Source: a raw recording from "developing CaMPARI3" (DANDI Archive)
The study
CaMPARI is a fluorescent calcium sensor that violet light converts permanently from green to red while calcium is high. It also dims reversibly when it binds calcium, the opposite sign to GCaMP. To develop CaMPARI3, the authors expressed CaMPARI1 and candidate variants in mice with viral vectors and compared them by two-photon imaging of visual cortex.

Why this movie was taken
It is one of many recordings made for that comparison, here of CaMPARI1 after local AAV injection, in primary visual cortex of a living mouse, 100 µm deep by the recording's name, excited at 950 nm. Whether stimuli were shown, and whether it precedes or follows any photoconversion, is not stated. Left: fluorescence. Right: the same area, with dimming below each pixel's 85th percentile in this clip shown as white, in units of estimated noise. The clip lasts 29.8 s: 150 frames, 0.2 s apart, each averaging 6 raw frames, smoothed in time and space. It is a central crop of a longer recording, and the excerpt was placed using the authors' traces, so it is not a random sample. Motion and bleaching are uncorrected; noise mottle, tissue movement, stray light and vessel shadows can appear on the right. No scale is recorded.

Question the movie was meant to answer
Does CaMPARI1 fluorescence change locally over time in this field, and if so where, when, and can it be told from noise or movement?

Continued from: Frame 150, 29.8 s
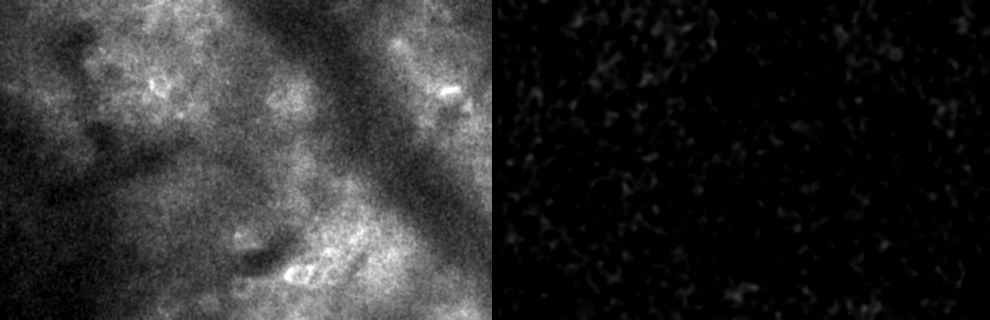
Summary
CaMPARI1 fills the cytoplasm of AAV-infected neurons and dims reversibly on binding calcium, so a firing cell should darken within its outline and recover as calcium is cleared and the sensor slowly releases it. The cortex starts near baseline. One ring-shaped soma beside the small vessel then dims by about 22% (from 7.4 s, peak 8.4 s), pauses on a shelf near 13%, and has recovered by about 12.6 s, while adjoining somata hold their brightness. A profile at that vessel's edge dims by about 12% from 12.2 to 15.2 s, together with two distant sites: a patch in bright neuropil at the far edge and a ring beside another dark gap. A third cell, just past the vessel's end, dims at about 17.2 s, more strongly at 24.0 s and again at 26.6 s, recovering only halfway between the last two. Another patch at the field's edge (from 19.4 s) and a dim profile beside the third cell (from 20.8 s) probably respond too, and the far-edge patch dims again, as a ring, at 22.8–25.8 s. Bursts of spikes are the likely cause, though not measured. The clip ends with a weak, undecided dip in the third cell.

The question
The movie answers clearly that CaMPARI1 fluorescence changes locally, but only partly where and when every change occurs. The first soma gives the best evidence: at 8.4 s its dimming fills the cell far above the mottle and its rim fades, and by 12.6 s the rim has returned in place. Stable neighbours and reversal argue against movement, focus drift and bleaching; the tissue hardly shifts. The third cell's repeated, ring-shaped dimming, especially at 23.6–24.0 s and 26.6 s, is also separable from noise and from a very slight tissue shift at 26 s. The weaker sites exceed ordinary local fluctuation by less. Those at 12–15 s coincide with a shared dip of nearly 3%, so they remain probable or unproven; repetition as a ring strengthens the far-edge site. The excerpt was chosen from activity traces, so event rate cannot be inferred.

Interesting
1. Three widely separated sites dim together at 12–15 s, while the other probable responses come one after another, mostly near one small vessel. Shared input could link the three, or a common optical change could; in another recording from this animal, local dips also cluster when the overall signal falls. Confidence is low; longer, motion-corrected recordings with a calcium-insensitive reference label and shuffled-trace correlations would test this.

2. The third cell responds three times, at intervals of roughly 7 s and then 2–3 s, while the first shows one strong event. This could reflect different inputs, cell types or spike counts. I am fairly confident of the difference within this clip, but not of its cause. Targeted patch recording during imaging, with cell-type markers, would test it.

3. The first cell's recovery has a shelf at about 9.6–10.6 s before it resumes. Slow calcium release from the sensor alone would give a smoother return, so a short run of further spikes is possible, but noise could shape it too. Its weaker centre fits a sensor-poor nucleus, and a short taper could be a proximal dendrite. I am moderately sure of the nucleus and unsure of the rest. Patch recording of such a cell, a nuclear marker and fast imaging of the process would test these.

